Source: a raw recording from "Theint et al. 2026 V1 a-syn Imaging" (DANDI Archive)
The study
The authors inject primary visual cortex (V1) of Thy1-jRGECO1a mice with alpha-synuclein pre-formed fibrils, which seed aggregates like those of Lewy body dementias, or with a control solution, and image the awake mice through a cranial window over the following months.

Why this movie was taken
It is one of many recordings made to compare spontaneous and visually evoked activity between groups and over time. This one is spontaneous activity in front of a black screen, 2 months after injection; the file does not say which injection the mouse got. Awake, head-fixed; two-photon imaging of upper-layer V1. jRGECO1a is a red calcium indicator, brighter when neurons and their processes fire; it does not report aggregates. Left: fluorescence. Right: rise above each pixel's baseline (dF/F, black 0% to white +92%), more smoothed; faint flickering grain is photon noise. A 59.6 s excerpt from a 5 min, 10 Hz recording, 4 raw frames averaged, so 0.4 s per frame; brief events are blurred. Pixels 1.1 µm, each panel about 410 µm wide. Sideways motion was aligned; motion in depth remains. No stimulus times.

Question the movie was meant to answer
Which cells and processes are active without a visual stimulus, how often, and are they active together or separately?

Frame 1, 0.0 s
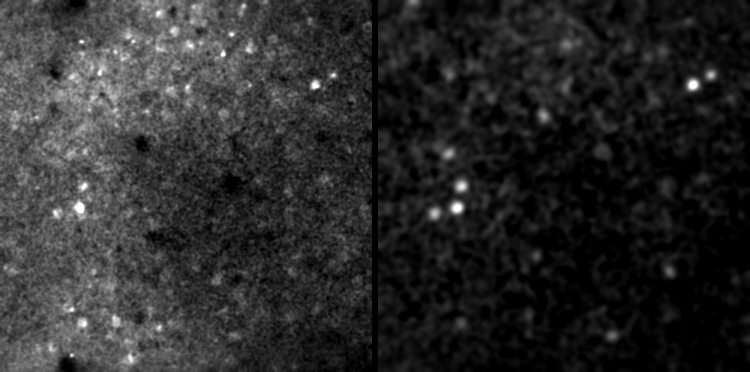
These are excitatory, mostly pyramidal, neurons in upper V1 of an awake mouse, together with the dendrites and axons packed around them. Spikes open voltage-gated calcium channels, and jRGECO1a brightens as calcium enters, then dims as calcium is pumped out and the indicator unbinds; in V1 of Thy1-jRGECO1a lines the signal halves in about 110 to 180 ms (PMC6181368), well inside one 0.4 s frame. With only a black screen in view, activity should come mainly from recurrent cortical input, thalamic drive and behavioural state. Fibril-seeded alpha-synuclein could alter synapses and excitability, but neither the injection nor any aggregates can be identified here.

At this moment the network is sparsely active. Three neighbouring cells, 20 to 30 µm apart, stand well above baseline, with a weaker fourth nearby, and a separate pair is active across the field; most of the remaining tissue is near baseline. The active profiles are mostly 9 to 11 µm wide, so they are probably somata rather than dendrites cut in cross-section. Neighbours firing together could share input or happen to coincide. Dark round gaps in the neuropil are probably blood vessels, which lack indicator. One frame cannot show when these events began; whether cluster members rise and fall together will be the test.

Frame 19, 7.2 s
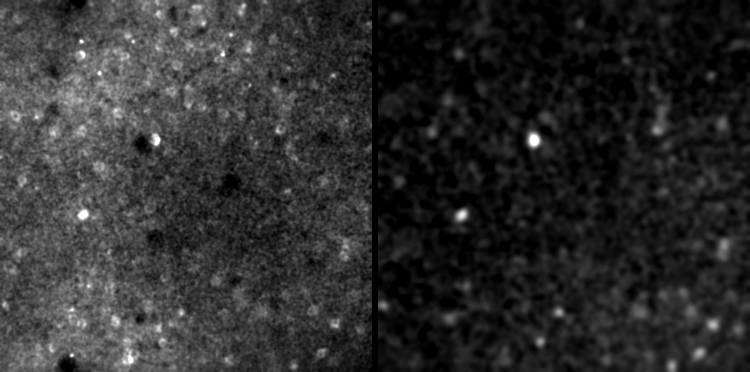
The neurons fire in brief, staggered events, with different small sets active at each moment and a few broader rises. The starting cluster answers the earlier test: by 1.2 s one member is near baseline while the others have faded unequally, and at 2.0 s another fires strongly without them. That favours separate cells sharing only some input over a fixed unit.

Shared activity then comes and goes. At 2.8, 4.8 and 6.0 s the neuropil rises by about 10% and many scattered somata join, with quieter moments at 3.6 and 5.6 s. The distant pair strengthens together from 3.6 to 4.4 s, when two cells of the original cluster also fire again, so some company does recur. Most responders at 4.8 and 6.0 s differ. By 7.2 s one cell beside a vessel and another next to the original cluster respond strongly, while a looser group across the field rises weakly. Such turnover probably reflects changing recurrent and state-related input acting on cells with their own additional inputs.

Many active profiles are about 10 µm wide, some with dark, probably nuclear centres, which confirms that they are somata.

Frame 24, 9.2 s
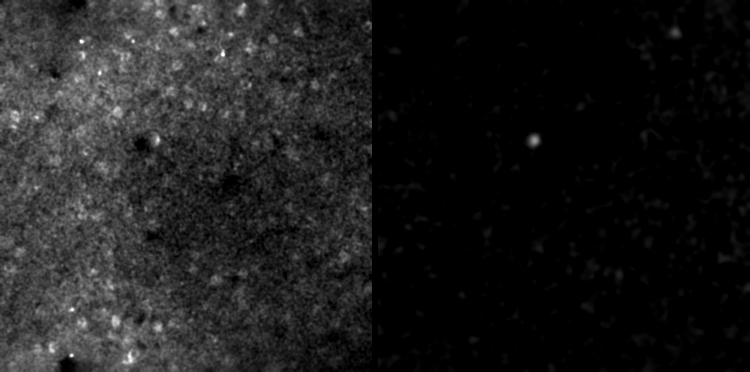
The neuron beside the vessel keeps firing while its neighbours drop out. Its calcium falls through 7.6 and 8.0 s without reaching baseline, climbs steeply at 8.4 s to about 1.5 times above rest, stays high at 8.8 s and is fading again by 9.2 s. The second rise needs fresh calcium entry, and the slow first fall outlasts jRGECO1a's own decay, so the cell probably kept spiking at a lower rate between two bursts. The other strong responder at 7.2 s is almost at baseline by 7.6 s, and the looser group across the field fades with it, so their co-activity was brief.

At 8.4 s scattered somata and the surrounding neuropil rise weakly in one half of the field, then subside, and by 9.2 s the network is nearly silent. This could be shared input reaching a local population of cells and processes. The drops within 0.4 s are no faster than jRGECO1a allows in these mice (PMC6181368), and the fine structure of the tissue does not change across them, so they most likely show firing that stopped.

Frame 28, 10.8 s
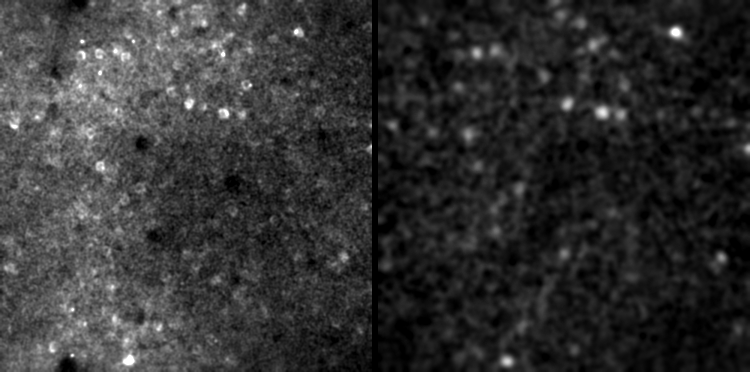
The network leaves its quiet spell and recruits many neurons in little over a second. The vessel-side cell has fallen almost to baseline by 9.6 s and stays there, so its bursts have ended and it does not join the new wave. At 10.0 s the neuropil rises first, weakly and mainly on one side; at 10.4 s scattered somata follow, and by 10.8 s many somata and neuropil across most of the field are raised, the neuropil by about 10%. That order fits shared input, recurrent or state-related, bringing cells to threshold.

Recruitment is still staggered. In one row of neighbouring cells, one active at 10.4 s fades by 10.8 s, another keeps rising, and two more join, so shared drive does not make them fire as a unit. The strongest responder lies near the field edge, well away from that row, and roughly doubles its signal from 10.4 to 10.8 s. Several responders are rings around dark nuclei, which supports the soma reading. The tissue's fine structure is the same before and during the rise, so it is hard to attribute to a change of depth.

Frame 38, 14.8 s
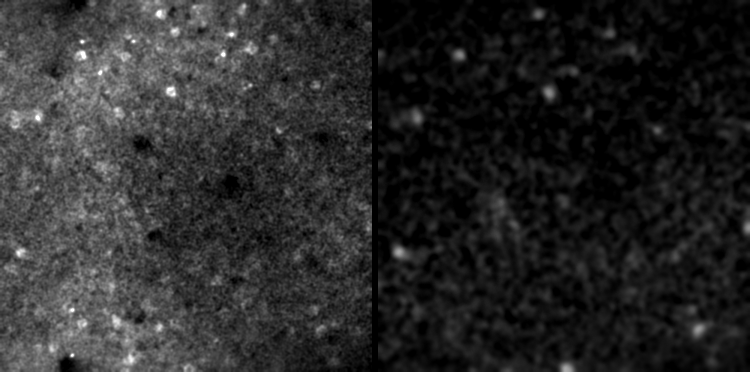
The widespread recruitment gives way to small, changing sets of firing neurons, then spreads again. One cell of the row peaks at 11.2 s, after its neighbours, and by 11.6 s all of them are only faintly above baseline while their ring-shaped somata remain visible. Calcium clearance explains this fade.

As that group quiets, other cells fire. One peaks at 11.6 s, is near baseline by 12.8 s and returns at 13.2 s. Another, strong at 12.0 s, is back at baseline by 13.6 s and rises again at 14.8 s, probably a second burst. A third, near the field edge, is raised from 11.6 to 12.4 s, weak at 12.8 s, then raised again at 13.6 and 14.8 s. Some neurons thus recur within seconds, but on separate schedules.

The neuropil rises diffusely to about 11% around 13.6 s, as high as at 10.8 s, and subsides by 14.8 s. About as many somata are raised with it as at 10.8 s, but only moderately and in a different set. This could be shared input that drives axons and dendrites broadly while bringing most cells to only a few spikes.

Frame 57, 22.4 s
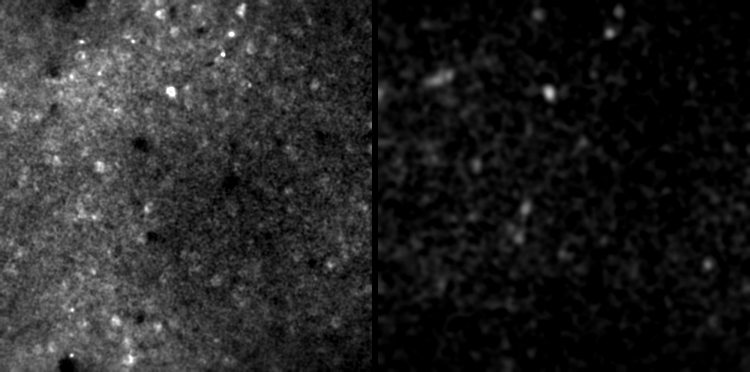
Single neurons burst strongly while the network around them is quiet, and local co-activity comes and goes between. The cell that was rising at 14.8 s peaks alone at 15.2 s with the neuropil at baseline. A new scattered set is active at 16.0 s and has faded by 17.2 s. At 17.6 s two cells about 80 µm apart, one of them from the pair active at 0.0 s, go from baseline to strong signals with the neuropil still flat; one holds through 18.0 s. A cell cut by the field edge then stays very bright from 18.4 to 18.8 s. Strong firing therefore needs no broad rise, which points to each cell's own inputs.

Other cells keep separate schedules. One neuron is high at 18.4 s, low at 20.0 s and active again from 20.8 to 22.0 s, when it is the strongest in the field, while another about 50 µm away is strongest at 20.0 s. At 21.2 s several somata spread over about 140 µm rise together, probably through common or recurrent input. By 22.4 s the 15.2 s burster, one of that group, is the strongest again while most others are near baseline, so membership in such a group is loose and cells recur in different company.

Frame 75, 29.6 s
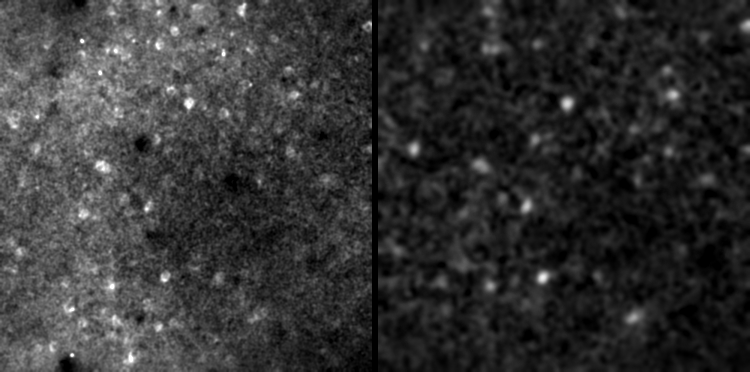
The network alternates between lulls and broad recruitment, with different neurons taking part each time. At 22.8 s the neuropil rises by about 9%, and the neuron beside the vessel, the one that burst at 8.4 s, fires strongly and peaks at 23.2 s as the neuropil falls. By 23.6 s it is almost the only active cell, and at 24.0 s the whole field drops into a deep lull. Activity returns within 0.4 s: at 24.4 s one cell fires strongly, and by 24.8 s it peaks with two neighbours, all within about 60 µm, while the neuropil is already back at baseline. That group has faded by 26.0 s, when a scattered set of somata and the neuropil are raised across most of the field.

Activity then collapses to a couple of cells at 27.2 s and near silence at 28.4 s. From 28.8 s the vessel-side cell and the neuropil rise, and by 29.6 s some twenty widely spaced somata are raised. Co-activity over hundreds of micrometres fits shared recurrent or state-related drive better than a local cluster. Most responders differ from those at 26.0 s, so the drive probably changes how many cells fire more than it selects a fixed ensemble.

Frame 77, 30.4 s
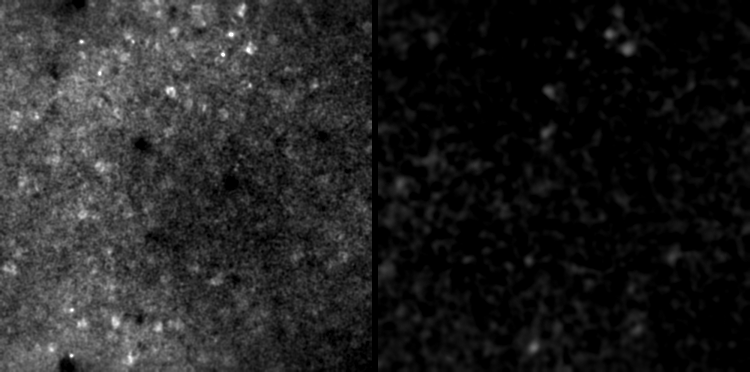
The broad recruitment ends almost as soon as it appears, leaving a few weakly active cells. By 30.0 s most of the strong responders, spread over hundreds of micrometres, are near baseline and the neuropil has dropped with them, which fits withdrawal of shared drive. The fade is uneven: one soma that joined the rise and the vessel-side cell, which was strongest at 29.2 s, are still raised at 30.0 s, perhaps because they fired longer. By 30.4 s a different sparse set is faintly raised, including two cells about 25 µm apart, while the neuropil falls further.

Several cells lose about four fifths of their signal within 0.4 s. That matches jRGECO1a in these mice, whose signal should fall by roughly 80 to 90% in that time once spiking stops (PMC6181368). The somata, vessel gaps and steady bright points keep the same fine structure through the rise and the fall, so the event was probably real synchrony lasting less than a second, with little help from tissue movement.

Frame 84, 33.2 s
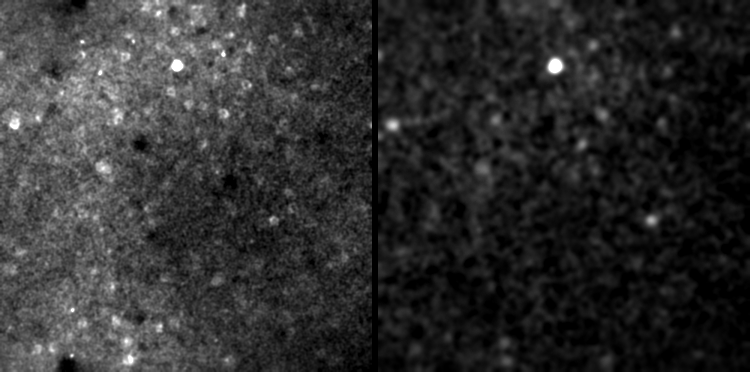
The network runs at a low level, with single neurons firing strongly in turn, until a broader rise returns at 33.2 s. At 30.8 s two neurons and several weaker ones are active; by 31.2 s only a few faint responders remain, and by 31.6 s there are almost none. One soma then fires almost alone, rising at 32.0 s, more than doubling its resting signal at 32.4 s and dropping to a weak signal by 32.8 s, with the neuropil at baseline throughout. This is probably a short burst driven by its own inputs.

At 33.2 s a different neuron goes from near baseline to about 90% above it within 0.4 s, which implies many spikes in quick succession. Two distant somata and several weaker ones fire with it while the neuropil rises over much of the field by about 8%, as expected if shared drive returned. A faint line about 50 µm long leads from the soma at the field edge; it may be its dendrite, filled with calcium by back-propagating spikes. That soma was already visible as a ring at 32.8 s and the surrounding structure is unchanged, so refocusing is unlikely to explain its rise.

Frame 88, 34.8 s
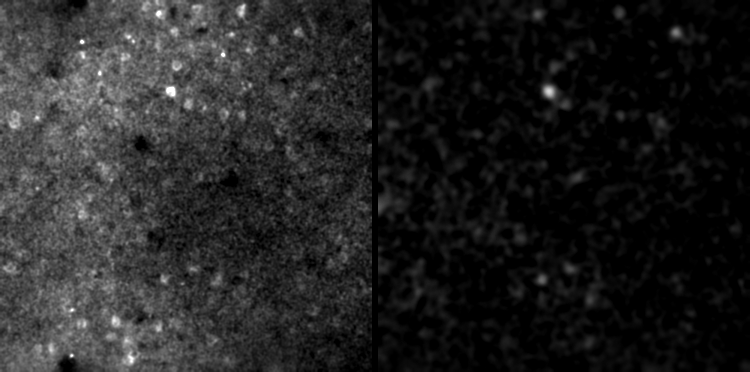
The neurons keep bursting one after another while the background activity around them dies away. The neuropil rise is broadest at 33.6 s, about 12%, and then a second cell, about 230 µm from the 33.2 s burster, fires still more strongly with several weaker ones. As the neuropil falls, other cells still take turns: a new soma is raised at 34.0 and 34.4 s, one at the field edge peaks at 34.4 s, and another fires at 34.8 s, when the neuropil is near baseline. Strong firing in single cells therefore does not require broadly raised activity, so these late bursts probably reflect each cell's own inputs.

The 34.8 s cell, the one that burst at 15.2 and 22.4 s, lies only about 30 µm from the 33.2 s burster but stayed quiet during that burst, so proximity did not make them fire together. The first two strong cells each stay high for a second 0.4 s frame before falling. That is slower than jRGECO1a's own decay in these mice, so they probably went on spiking. The edge cell drops in a single step, as expected when spiking stops.

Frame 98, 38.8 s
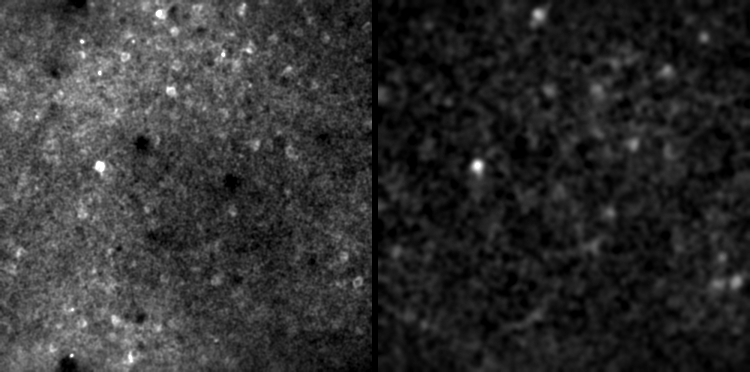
The network passes from a quiet spell into firing that moves from one neuron to the next. The 34.8 s burster is near baseline by 35.2 s. At 36.0 s the neuropil is raised by about 6%, yet only a few faint somata respond. The neuron beside the vessel, which also burst around 8.4, 23.2 and 29.2 s, then fires strongly at 36.8 and 37.2 s and has largely faded by 37.6 s. As it fades, several somata, mostly within about 100 µm, rise together while the neuropil stays moderately raised, fitting common or recurrent input.

That group separates at once: by 38.0 s one member has grown much stronger, another persists and others fade, while the neuropil falls. Shared drive probably brings these cells near threshold together, with each cell's own inputs deciding who bursts. By 38.8 s a different neuron dominates, the one that was strongest at 22.0 s, its soma already visible at 37.6 s. A cell near the field edge is active at 36.8 to 37.2 s and again at 38.4 to 38.8 s but not between. Faint thin streaks at 38.8 s may be active dendrites or axons, as the neuropil rises again.

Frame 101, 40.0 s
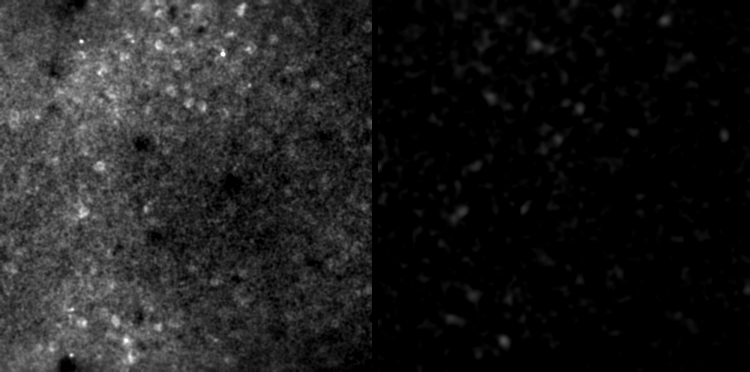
The network drops from a single strong burst into one of its deeper lulls. The neuron that dominated at 38.8 s fires on, holding its level at 39.2 s while its distant co-active partners, including the pair near the field edge, fade. The neuropil is still raised then by about 10%, so its continued activity again fails to carry those cells along. Because jRGECO1a's signal should halve well within one frame, holding steady means the cell is still spiking. By 39.6 s it is only moderately raised, with two or three faint responders elsewhere, and at 40.0 s somata and neuropil are almost uniformly at or below baseline, as expected if shared drive were withdrawn.

The lull looks real. Somata stand out as rings at 40.0 s mainly because the neuropil between them is darker; the steady bright points, vessel gaps and cell positions are as they were at 38.8 s, and the burster's own soma remains visible. The thin streaks are gone by 39.2 s, so they remain unexplained.

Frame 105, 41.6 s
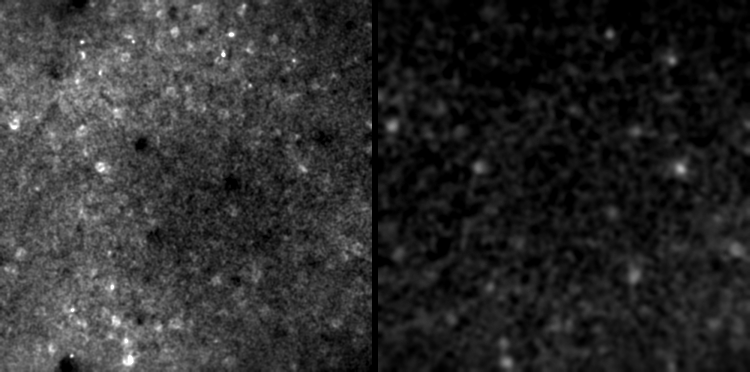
The network climbs out of the lull in sequence: single cells fire first, the neuropil rises next, and widely spaced neurons then join. At 40.4 s one compact profile is clearly active with only weak responders elsewhere, and it fades gradually through 41.6 s. From 40.8 s the 39.2 s burster, about 200 µm away, is raised again and stays active, probably through repeated spiking, so it is among the first cells to return as well as the last to fall silent. At 41.2 s the neuropil lifts over the lower half of the field, and by 41.6 s over most of it, as a new set of somata more than 300 µm apart becomes active. The strongest was only faintly raised 0.4 s earlier. Neuropil leading most somata fits shared drive building before cells reach threshold, as suggested at 10.8 s.

The fine structure of the tissue is unchanged through this rise, so the early returners and the late recruits are both more likely to be firing than coming into focus. Ring-shaped somata are harder to see at 41.6 s because the neuropil around them has brightened.

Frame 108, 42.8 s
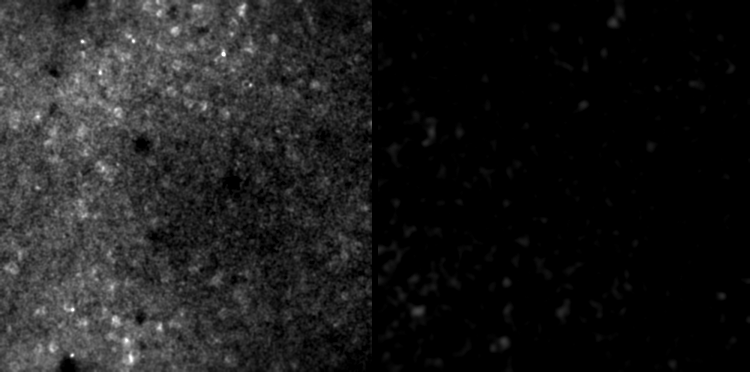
The network's shared activity peaks at 42.0 s and then collapses, with one neuron bursting strongly at the peak. At 42.0 s the neuropil is raised across nearly the whole field, by about 10%. The cell that had been moderately active since 40.8 s now nearly doubles its signal, matching its own burst at 39.2 s, while most of its distant co-active partners fade. On the far side of the field, one responder gives way to another about 20 µm away. Diffuse drive again coincides with selective firing, probably set by each cell's own inputs; this neuron's readiness to burst again within three seconds suggests it is unusually excitable or strongly driven.

By 42.4 s the burster is only weakly raised and the neuropil has fallen below its usual level. By 42.8 s the field is nearly silent, consistent with withdrawn shared drive. The fall is as fast as jRGECO1a allows but no faster (PMC6181368), and the burster's ring, the vessel gaps and the steady bright points are unchanged, so loss of focus is not needed. The strongest responder at 41.6 s had already faded by 42.0 s while the neuropil was still high, so it probably fired only briefly.

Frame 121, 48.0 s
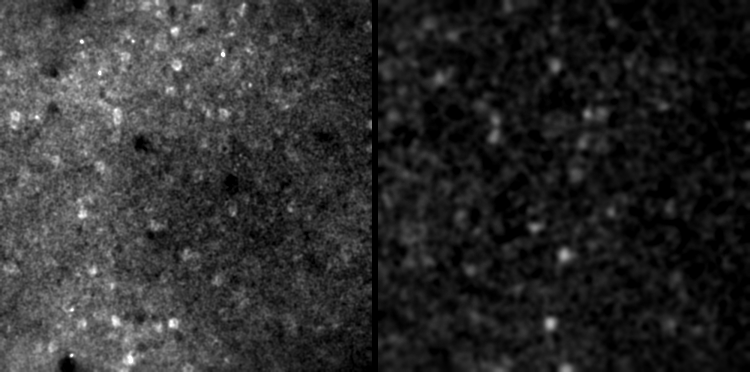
The network repeatedly rises out of its lull, but shared activity recruits very different numbers of neurons. At 43.6 s the neuropil is modestly raised over most of the field, yet only one soma near the field edge fires strongly, with a few weak responders including the vessel-side cell. By 44.4 s a different edge cell, about 25 µm away, is active instead. At 44.8 s a local group fires, led by two somata about 45 µm apart that stay strong at 45.2 s as the neuropil returns to baseline, so local or private input outlasts the diffuse rise. Only faint scattered responders remain at 45.6 s; another soma fires at 46.0 s, and two cells about 140 µm apart stand out at 46.4 s, one of them the vessel-side cell, which peaks at 46.8 s.

At 48.0 s the neuropil rises again by about 7%, this time with more than ten somata spread over more than 300 µm, including two close pairs. Shared input probably depolarises many cells, while each cell's own inputs, or the strength and synchrony of the drive, decide how many spike. The tissue structure does not change at this step, so these responders are probably firing rather than refocused.

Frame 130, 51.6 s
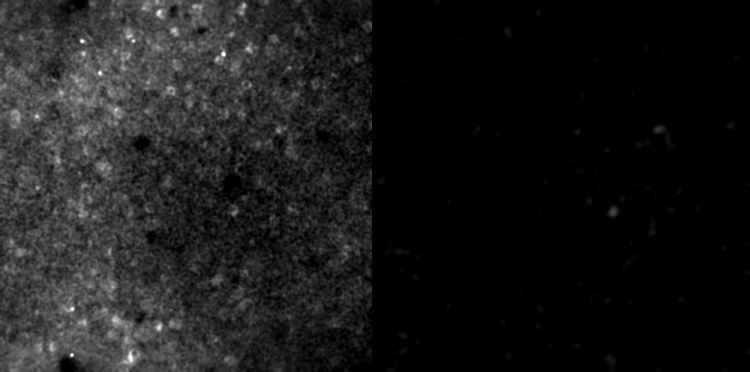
The network's broad activity changes hands before it falls quiet, then a few neurons burst and the field sinks into its deepest lull so far. At 48.4 s the neuropil is still raised but a partly different set of somata is strongest, and by 48.8 s nearly all have faded. At 49.2 s the edge neuron that fired at 43.6 s bursts strongly while the neuropil is near baseline, and it is weak again at 49.6 s.

By 50.4 s a second edge neuron, about 90 µm from the first and already active at 34.4, 37.2 and 38.4 s, bursts strongly. A distant edge cell and a close pair fire with it, fitting shared drive that recruits selectively. The second edge neuron holds at 50.8 s while the pair fades and other somata join. One of these, a soma about 30 µm from a vessel, was moderate at 50.4 s, peaks at 50.8 s, and is still clearly raised at 51.2 s when nearly all the others have dropped out, which suggests it spiked longer.

At 51.6 s the neuropil falls about 10% below its usual level across the field. The somata of both late bursters, the steady bright points and the vessel gaps look as before, so this is probably a real withdrawal of activity.

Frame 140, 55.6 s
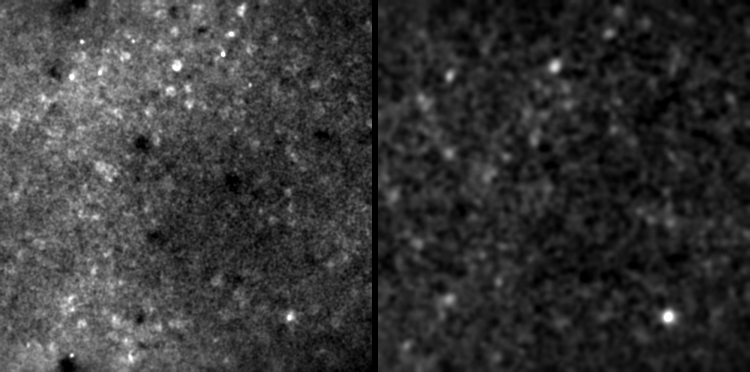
The network leaves the lull through firing in a few cells, then local groups, before shared activity spreads across the field. Activity stays very low until 53.6 s, when one neuron near the field edge fires. At 54.0 s three other somata, spread over about 200 µm, fire strongly together with only a small neuropil rise; one of them is the cell that peaked at 50.8 s. Two of the three are near baseline 0.4 s later, so this was a brief coincidence of strong bursts. By 54.4 s two neighbours within about 40 µm of the 53.6 s cell are stronger while it has dimmed, and it is raised again at 54.8 s alongside them although the neuropil is below its usual level. Local recurrent input could support this overlapping firing, but their different timing argues against a fixed unit.

By 55.6 s that trio is weak, while the neuropil is raised almost everywhere by about 13%, its strongest rise so far. Two neurons about 300 µm apart now burst strongly with many weaker responders, again suggesting shared drive with selective spiking. The fine structure of the tissue is the same before and during this rise, so it is probably real activity, perhaps with a change of behavioural state.

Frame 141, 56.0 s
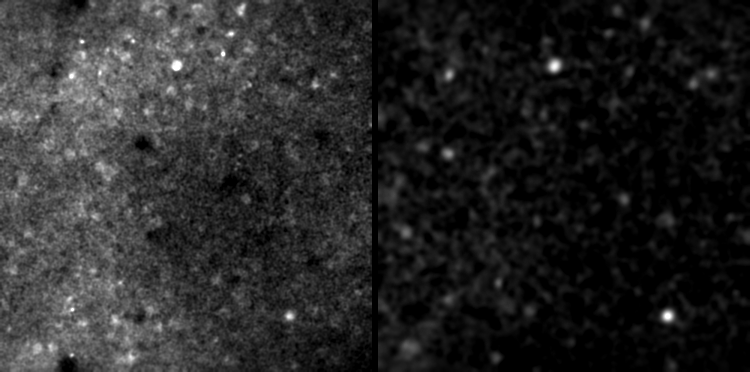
The network's shared activity collapses while a few neurons keep firing. The neuropil, raised almost everywhere at 55.6 s, drops sharply by 56.0 s and most weak responders fade with it. One of the two strong bursters holds its level or rises slightly although its surroundings have dimmed, which implies fresh calcium entry and continued spiking. The other, about 300 µm away, is still far above baseline but slightly lower, so it probably fired on at a lower rate. Two weaker cells also persist. Firing therefore outlasts the diffuse rise in selected cells, probably through their own inputs.

The close pair that was active at 0.0 s is now weakly raised again, both cells together, so these two neighbours share company more than once in the minute.

The neuropil's fall within 0.4 s is steep but within what jRGECO1a's decay allows in these mice (PMC6181368). Somata, vessel gaps and the steady bright points are hardly changed between the two moments, so tissue movement probably adds little here.

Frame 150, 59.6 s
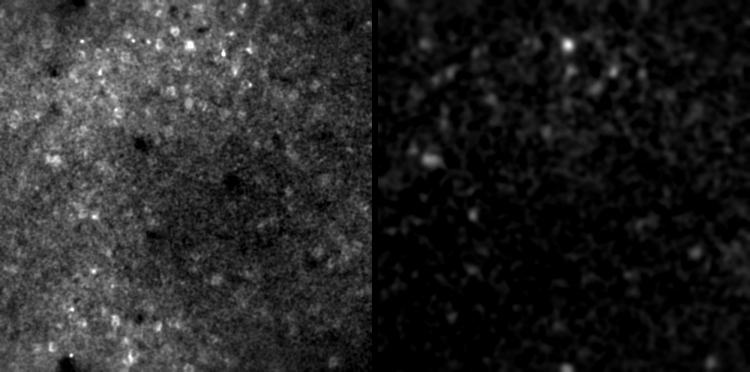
The network ends the excerpt in low-level, rotating activity, without another strong field-wide rise. Both strong bursters from 56.0 s are spent by 56.8 s, leaving only faint signal, as expected after calcium clearance. A neuron on the opposite side of the field is already rising then, peaks at 57.2 s and fades by 58.4 s. A group in the upper field follows at 57.6 s. At 58.4 s scattered cells fire, one of the close pair from 0.0 s strongly and without its partner, and it holds through 58.8 s. A new strong burster appears at 59.2 s and holds through 59.6 s. One cell, already active at 56.0 s, weakens, fires at 57.2 to 57.6 s, and peaks at 59.2 s, so individual neurons recur within seconds on their own schedules.

From 56.4 to 58.8 s the tissue moves, probably because the mouse does: at 57.2 and 58.4 s somata and even the steady bright points are smeared sideways, and by 59.2 s the same structures are sharp again. Weak responders in this stretch are therefore uncertain; the strong ones are safer. This movement begins only after the large neuropil rise at 55.6 s.

Over this minute, neurons mostly fired separately, with brief, loosely shared episodes. Nothing here identifies the injection.

